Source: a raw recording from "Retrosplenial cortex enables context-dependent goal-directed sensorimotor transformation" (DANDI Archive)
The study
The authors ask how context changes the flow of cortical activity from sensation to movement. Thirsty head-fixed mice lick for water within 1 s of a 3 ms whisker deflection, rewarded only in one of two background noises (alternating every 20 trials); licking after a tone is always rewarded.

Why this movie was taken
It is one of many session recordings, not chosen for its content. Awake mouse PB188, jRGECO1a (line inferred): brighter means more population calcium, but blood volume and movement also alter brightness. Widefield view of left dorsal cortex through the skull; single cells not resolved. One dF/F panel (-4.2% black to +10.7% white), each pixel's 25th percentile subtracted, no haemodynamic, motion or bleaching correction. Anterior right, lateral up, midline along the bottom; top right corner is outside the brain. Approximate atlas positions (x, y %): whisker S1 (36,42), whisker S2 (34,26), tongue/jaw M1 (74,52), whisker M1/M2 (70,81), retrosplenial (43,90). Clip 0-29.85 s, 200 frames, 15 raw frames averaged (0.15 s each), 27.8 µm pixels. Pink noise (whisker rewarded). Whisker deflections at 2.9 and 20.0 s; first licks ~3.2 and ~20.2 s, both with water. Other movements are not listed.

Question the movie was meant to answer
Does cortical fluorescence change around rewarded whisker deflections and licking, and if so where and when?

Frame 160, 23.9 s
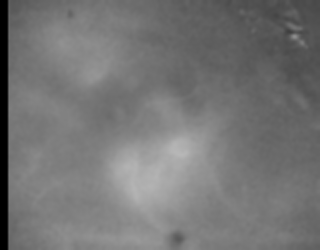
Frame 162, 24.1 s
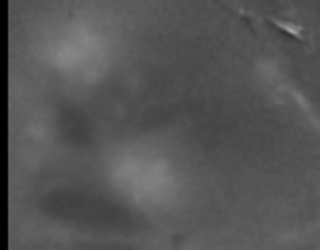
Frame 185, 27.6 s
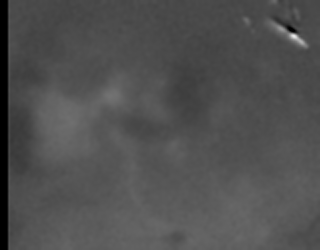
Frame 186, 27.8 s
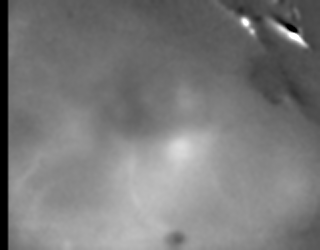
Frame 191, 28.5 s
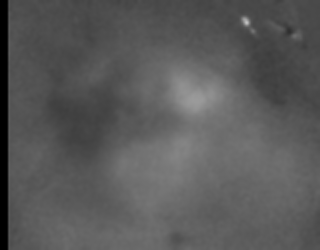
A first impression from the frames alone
Sharply bounded paired silencing of posterior cortex. Seen: a round posterior area falls below the display limit at 26.4 s while anterior cortex barely changes; the notes record an earlier dip at 26.0 s with recovery in one step between them. Edge displacement is small. Inference: a large population falls silent and re-fires as a unit, like a local down state or part of a slow visual rhythm. This speed is hard to explain by blood volume.

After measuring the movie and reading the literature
Brief dimming of posterior cortex
In one awake mouse the back of the cortex (probably visual areas) dimmed by 3-4% and recovered within about 0.15-0.3 s, twice in half a second; this is most likely ordinary, fast, area-shaped brain activity rather than a special shutdown.

Tests this claim most needs could not be run: raw-rate frames, a same-animal blood signal, spikes, pupil and retinotopy. Those that could be run came out against a discrete 'silencing'.

What is seen: at 25.95 s posterior dF/F fell to about -3%, was back above zero 0.15 s later, then fell to the display floor at 26.4 s. About 8-9 mm2 dropped below -2%; wM1 fell by under 1%, and auditory cortex was bright at the first dip. The image had not shifted at those frames. The edge is a slope about 1.2 mm wide, hardened by clipping, and the pair is not special: this movie has 6 distinct posterior dips by the same criterion, and somatosensory-motor cortex goes as dark at 0.75-1.7 s.

It is probably calcium. Similar dips occur in 4 of 4 other jRGECO1a movies opened, 24 crossings in all with main, but 20 of these are from one mouse and the other two mice give 2 each. The single tdTomato movie, from a fourth mouse, has none, although a pasted-in dip is found at 36 of 36 positions.

It is not shown to be a population falling silent. Sharp upward events equal downward ones, 24 and 24, and a random series with the same memory and step size gives as many dips as observed in both movies tested. What distinguishes the events is amplitude and area-like shape rather than number or sign. The dips do not prefer stillness: their rank on a crude movement proxy is at chance, 0.52. I therefore withdraw quiet wakefulness as shown.

A blurred 3-6 Hz visual rhythm remains possible (about 30%). Dips cluster within 0.5 s in 2 of 5 movies, but the test is uncorrected, ignores autocorrelation, counts f176/f177 twice, and includes laser periods. Autocorrelation shows no posterior peak at 0.2-0.5 s. Averaging halves a 4 Hz rhythm and removes most of 5-6 Hz, so it may hide or alias one, but it cannot invent a local 3-4% fall.

Nearest opened work: widefield calcium in task mice tracks spiking up to 8 Hz and carries 3-6 Hz power (PMC7758730); V1 has a waking 3-6 Hz rhythm with 50-150 ms gaps (PMC6367010); V1 and retrosplenial cortex share 5-Hz bouts (PMC12894671). The source passages searched analyse stimulus-aligned averages and do not discuss such events. The result is ordinary: a clear single-trial picture of known ongoing activity. The 100 Hz raw frames with face and pupil video would settle the rest.

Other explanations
(a) Discrete local down state or micro-sleep, 10%: fits the single event by eye; the count, the up/down symmetry and the movement proxy give it no support; EEG, spikes and pupil unavailable. (b) Blood volume, 5%: too fast and local, but the only control is another mouse and no same-animal reflectance exists. (c) Movement or focus, 3%: shift 0.15 px or less at these two dips; but 3 of 4 dips in rec_16214093 have movement rank 0.87 or more, so movement is not excluded there. (d) Illumination or display clipping, 2%: auditory cortex does not dim at f174, which is unclipped; clipping shapes only f177. No separate probability is given to epileptiform activity; no giant spike precedes the dips.

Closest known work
Nearest: PMC7758730 (Jacobs 2020, passages opened): widefield calcium in task mice tracks local spiking up to about 8 Hz; 3-6 Hz power, mainly global, rises with disengagement. Same signal type and task setting; differs: power statistics, GCaMP.
PMC6367010 (Senzai 2019, passages opened): waking 3-6 Hz V1 rhythm with 50-150 ms non-spiking periods, vanishing with movement. Differs: electrodes, clear rhythm, movement dependence (not seen here).
PMC12894671 (White 2026, passages opened): spontaneous 5-Hz bouts in V1 and similar activity in retrosplenial cortex, widefield voltage. Differs: voltage, clear 5 Hz.
PMC6510533 (passages opened): ongoing bilateral widefield fluctuations. PMC5648115 (passages opened): delta-band calcium; 1.5 Hz peak in anaesthesia, absent awake.
Abstracts only: PMC4686423, PMC12632314, PMC5593855 (describing local off-states in awake rats). Not available: PMC5444194, PMC8815448.
Left as new: only a single-trial picture in jRGECO1a of a fast posterior dip; no new phenomenon is established.

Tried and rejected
Discrete-event test (AR(1) null, up against down): no excess. Quiet-state test (movement rank): chance; tongue/jaw M1 level before the dips has mean rank 0.44, with 2 of 24 above 0.8. Rhythm by autocorrelation: none in posterior ROI at 0.2-0.5 s; spectra show no clear peak, only an untested bump near 3.6 Hz in rec_16214101. Skew of posterior ROI in main 0.04; elsewhere -0.61 to 1.32, no consistent sign. Motion and clipping as the cause of f174: rejected. tdTomato with the threshold scaled by 0.5: 0 events; by 0.3 and 0.2: 1 and 3.
Averaging: simulated bouts averaged over 0.15 s keep 0.46-0.48 of their amplitude at 4 Hz, 0.23-0.30 at 5 Hz and 0.07-0.18 at 6 Hz. So averaging lowers amplitude and can alias a fast rhythm into an apparent slow pair; it cannot create a local 3-4% fall from a steady signal. The 25th-percentile subtraction only shifts each pixel by a constant. The 30 s excerpt limits event counts. Trial joins in rec_16214101 were excluded in checks but not in a check. Could not be run: raw-rate frames, same-animal haemodynamics, spikes or LFP, pupil, retinotopy.

